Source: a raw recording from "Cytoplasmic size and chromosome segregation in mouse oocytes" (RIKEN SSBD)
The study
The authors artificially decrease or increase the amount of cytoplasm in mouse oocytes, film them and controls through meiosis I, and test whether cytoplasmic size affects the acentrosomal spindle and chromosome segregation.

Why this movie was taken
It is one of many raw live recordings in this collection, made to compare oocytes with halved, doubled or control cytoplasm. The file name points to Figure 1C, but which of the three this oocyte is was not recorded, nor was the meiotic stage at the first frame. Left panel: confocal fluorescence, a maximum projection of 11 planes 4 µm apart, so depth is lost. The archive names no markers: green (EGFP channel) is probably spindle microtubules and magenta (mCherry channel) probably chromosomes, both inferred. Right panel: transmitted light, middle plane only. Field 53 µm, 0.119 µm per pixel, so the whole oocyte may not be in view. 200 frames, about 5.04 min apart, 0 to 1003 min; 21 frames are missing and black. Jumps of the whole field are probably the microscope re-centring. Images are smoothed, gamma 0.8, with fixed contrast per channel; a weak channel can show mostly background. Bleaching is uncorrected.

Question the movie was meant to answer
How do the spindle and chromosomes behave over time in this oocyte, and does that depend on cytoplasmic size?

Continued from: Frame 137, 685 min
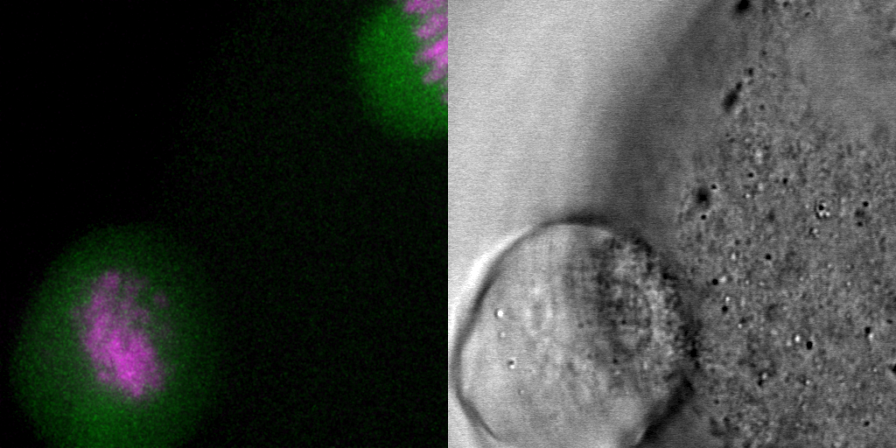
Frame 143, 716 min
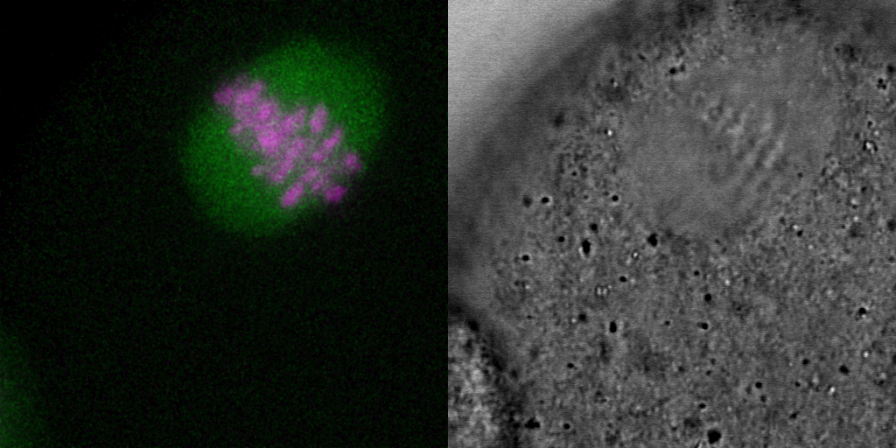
The oocyte holds at metaphase II, and its whole spindle returns to view as the field re-centres. The spindle is a broad barrel about 24 µm across, with chromosome-poor microtubule caps on both sides of the plate. Its pole-to-pole axis lies roughly parallel to the nearby cortex, the usual orientation in mouse eggs. Separate chromosome rods align with this axis, in fluorescence and as parallel bars in transmitted light, as expected if sister kinetochores are pulled toward opposite poles.

The plate is uneven: about 6 µm thick near the cortex but about 10 µm deeper inside, where chromosomes stagger and gaps open between 706 and 716 min. Tilt or small chromosome oscillations are likelier than anaphase II, because no two sets separate.

Once both can be measured, plate and polar body chromatin stay about 50 µm apart, so the earlier separation has largely stopped. The polar body still builds no distinct spindle before it mostly leaves the field.

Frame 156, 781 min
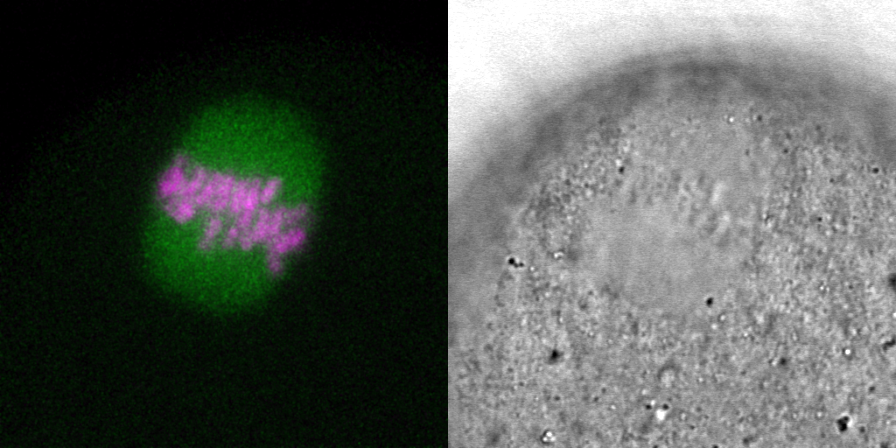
The oocyte remains arrested at metaphase II, as expected if EMI2 is still restraining the APC/C. Its chromosomes form a single plate across the spindle, with no second separation about 300 min after anaphase I began. The spindle keeps its size, about 26 by 20 µm with two broad microtubule caps, so microtubule growth and loss stay balanced.

Small chromosome movements continue. The uneven plate of 716 min becomes more even by 736–746 min, although one small body sits just off it toward the inner cap at 741 min. The plate then steps sideways by 781 min, with one body protruding toward the inner cap. This fits kinetochores oscillating under opposing pulls, although tilt could also offset neighbouring rods.

The spindle axis turns by nearly 40°, mostly by 736–741 min, then partly back by 781 min. Relative to the cell edge it goes from an angle of about 35° at 721 min to about 60° at 756 min and about 50° at 781 min, so it points obliquely at the cortex and the near-parallel orientation noted at 716 min was not stable in this projection. Cortical actin flow could swing the spindle, but rolling of the oocyte is at least as likely. The polar body has left the field.

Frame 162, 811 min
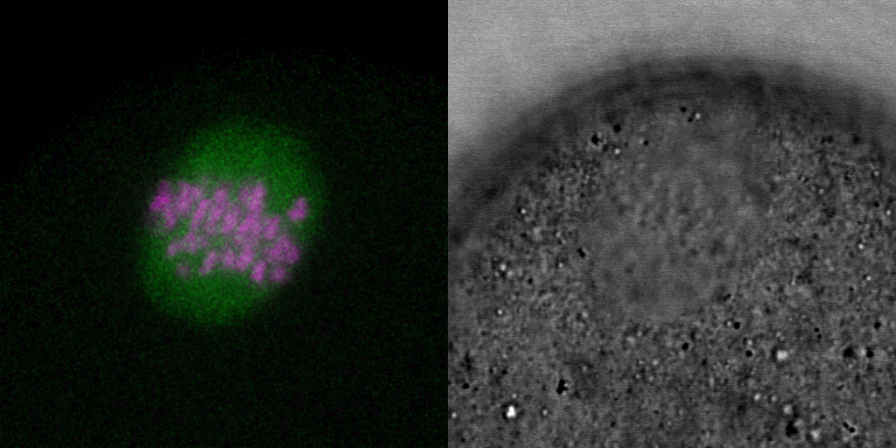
The oocyte still holds its chromosomes in one group at metaphase II, although the plate opens over the last 10 minutes. Until about 801 min it stays a stepped belt roughly 8 µm thick, and at 786 min many chromosomes appear as long rods parallel to the spindle axis, as expected if sister kinetochores are pulled oppositely.

From 806 min the chromosomes fan out. By 811 min they span about 11 µm along the axis as shorter, separate bodies, one of them set apart at the spindle's flank. The spindle is probably tilting toward end-on view again: its outline shortens only slightly, to about 24 µm, the rods look foreshortened, and transmitted light shows chromosomes across a broad disc in one plane. Actin flow or rolling of the whole oocyte could turn it.

Loosening of the plate, or early sister separation after spontaneous activation, is not excluded, but no clear gap divides two sets. The near cap stays about 6 µm from the cortex.

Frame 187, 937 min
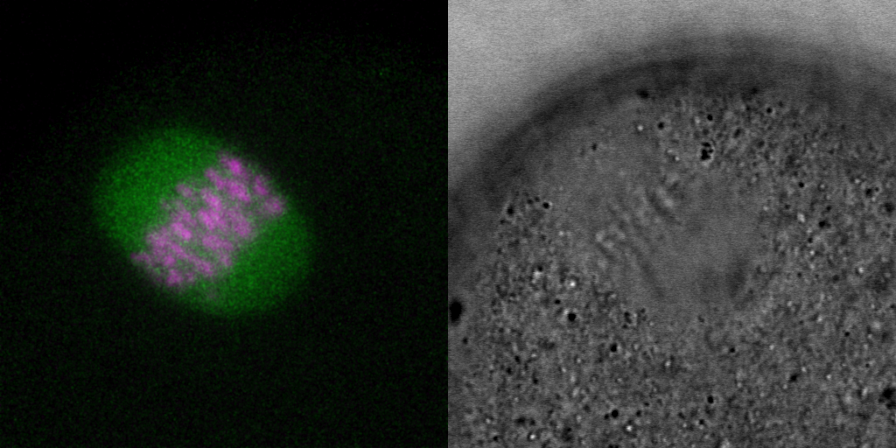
The oocyte stays arrested at metaphase II, and its chromosomes re-form a belt as the spindle swings into a more side-on view. By 832 min most of the fan of 811 min has closed, and the body set apart at the flank is no longer distinct. Rods parallel to the spindle axis appear by 852 min, also in transmitted light, as expected when sister kinetochores are pulled toward opposite poles. This favours tilt at 811 min and makes activation unlikely, since no two sets separate over two hours.

The belt remains loose, about 9–10 µm thick with staggered rods, probably from chromosome oscillation and the wide spindle.

The spindle keeps its broad caps, at about 25–29 by 19 µm. Its axis turns steadily from 852 to about 917 min, by roughly 45°, then slows. Its position under the cortex shifts much less, so it probably pivots in place, perhaps on actin-driven flow; out-of-plane rolling could still contribute.

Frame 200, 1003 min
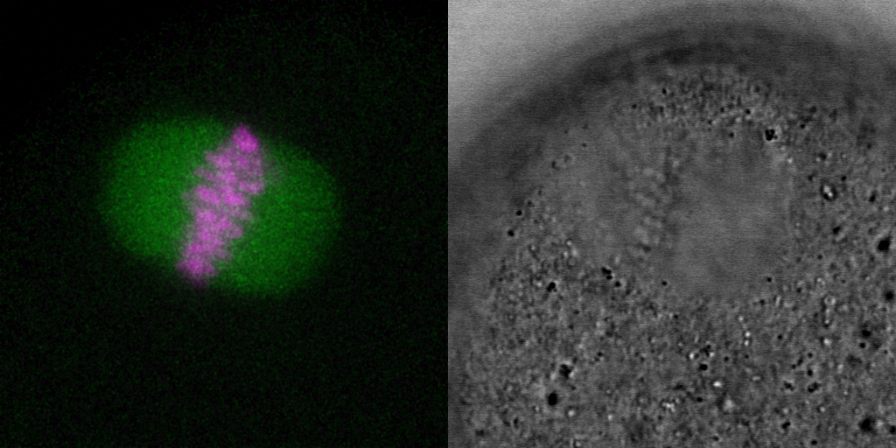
The oocyte ends the movie still in metaphase II, about 520 min after anaphase I began, with a tight, even plate again. At 942–948 min the belt is still loose, with one or two small bodies off one end of it. They are no longer distinct by 958 min, and the belt then narrows gradually from roughly 10 to 7 µm by 993–1003 min, about as thin as when the plate first formed at 630–640 min. The spindle keeps its two broad caps and looks slightly longer, about 28 by 20 µm against 26–27 µm at 937 min.

Its axis turns about another 20°, until it lies some 30° from the nearby cortex, still oblique. A narrower plate together with a longer spindle is what a more side-on view would give, so the looseness at 937 min was probably partly tilt, although better chromosome alignment could contribute. No sister separation appears, as expected if EMI2 still restrains the APC/C.

For the study's question, two genomes in a probably doubled cytoplasm shared one spindle and completed one division. Segregation accuracy and the effect of size cannot be judged from this oocyte alone.

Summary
A mouse oocyte builds its meiotic spindle without centrosomes: chromosomes and scattered organising centres raise microtubules, which motors sort into two poles. This cell began with two nuclei, probably after fusion of two oocytes. Both broke down at 20–30 min, as expected under shared CDK1 control. Their microtubule assemblies met by 66 min and became one ball by 131 min, with chromosomes mostly around its surface. An uneven shape at 192 min did not last as an axis. The spindle was bipolar, with a chromosome belt, by about 282–312 min, then appeared to tilt repeatedly. Its near side meanwhile approached the cortex, from about 11 µm away at 136 min to under 2 µm at 474 min, and the chromosomes' centre moved about 8 µm closer. Part of this was reshaping or rolling, but a slow migration to the cortex is likely. Anaphase I began between 474 and 479 min, about 450 min after nuclear breakdown. A dense midzone narrowed to a probable midbody by 559 min, leaving a large polar body. The retained chromosomes formed no visible nucleus, occupied a new array by 575 min and aligned in a broad meiosis II spindle by 625–640 min. No further separation followed by 1003 min, as expected under EMI2-dependent arrest.

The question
The movie answers the question partly. It shows behaviour well: two nuclei (0 min), one ball with chromosomes around its surface (141 min), a broad bipolar spindle (282–444 min), approach to the cortex (136–474 min), separation (479–499 min), and a metaphase II plate (625–1003 min, tight at 630–640 min and again at the end). It does not show whether cytoplasmic size matters. Doubling is inferred from the two nuclei and about 40 bivalents; three other recordings of the collection, with no sign of a second nucleus, show roughly 20 or fewer bodies before anaphase. In those three, caps at opposite poles appeared within about 60–150 min of nuclear breakdown, against about 250 min here. Two entered anaphase, one about 360 min after breakdown and one about 390 min after its first frame, by which time its nucleus had already broken down; the third had not by 822 min. This oocyte therefore bipolarised late, but the group of each recording is unknown and the sample is tiny. Genome content probably doubled too, so slow bipolarisation or a wide spindle cannot be assigned to cytoplasm alone. Segregation accuracy is unresolved because chromosomes overlap, planes are 4 µm apart, and the cell turned during anaphase.

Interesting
1. Two microtubule assemblies became one bipolar spindle, with no lasting multipolar stage. Motor crosslinking before pole formation may let acentrosomal spindles absorb extra chromosomes. I am confident of the merger, not the mechanism. Test it by inhibiting HSET or dynein in two-nucleus oocytes, and compare with fusions to enucleated cytoplasm to separate genome from volume effects.

2. The polar body, about 28 µm across, kept compact chromatin in diffuse microtubule signal but built no distinct spindle while in view (to about 711 min), whereas the oocyte did. Organising centres or spindle factors may be shared unequally, or abscission may isolate the polar body, although a thin microtubule strand still joined the two at 575–580 min. The contrast is fairly clear, the cause speculative. Track pericentrin and Ran-GTP, and test cytoplasmic continuity by photobleaching.

3. Bivalents were still off the belt at 444 min, and anaphase began by 479 min. The checkpoint may have tolerated them, but they could have joined unseen, so confidence is low. Image kinetochores and MAD1 or MAD2 in finer sections, with securin as the anaphase timer.

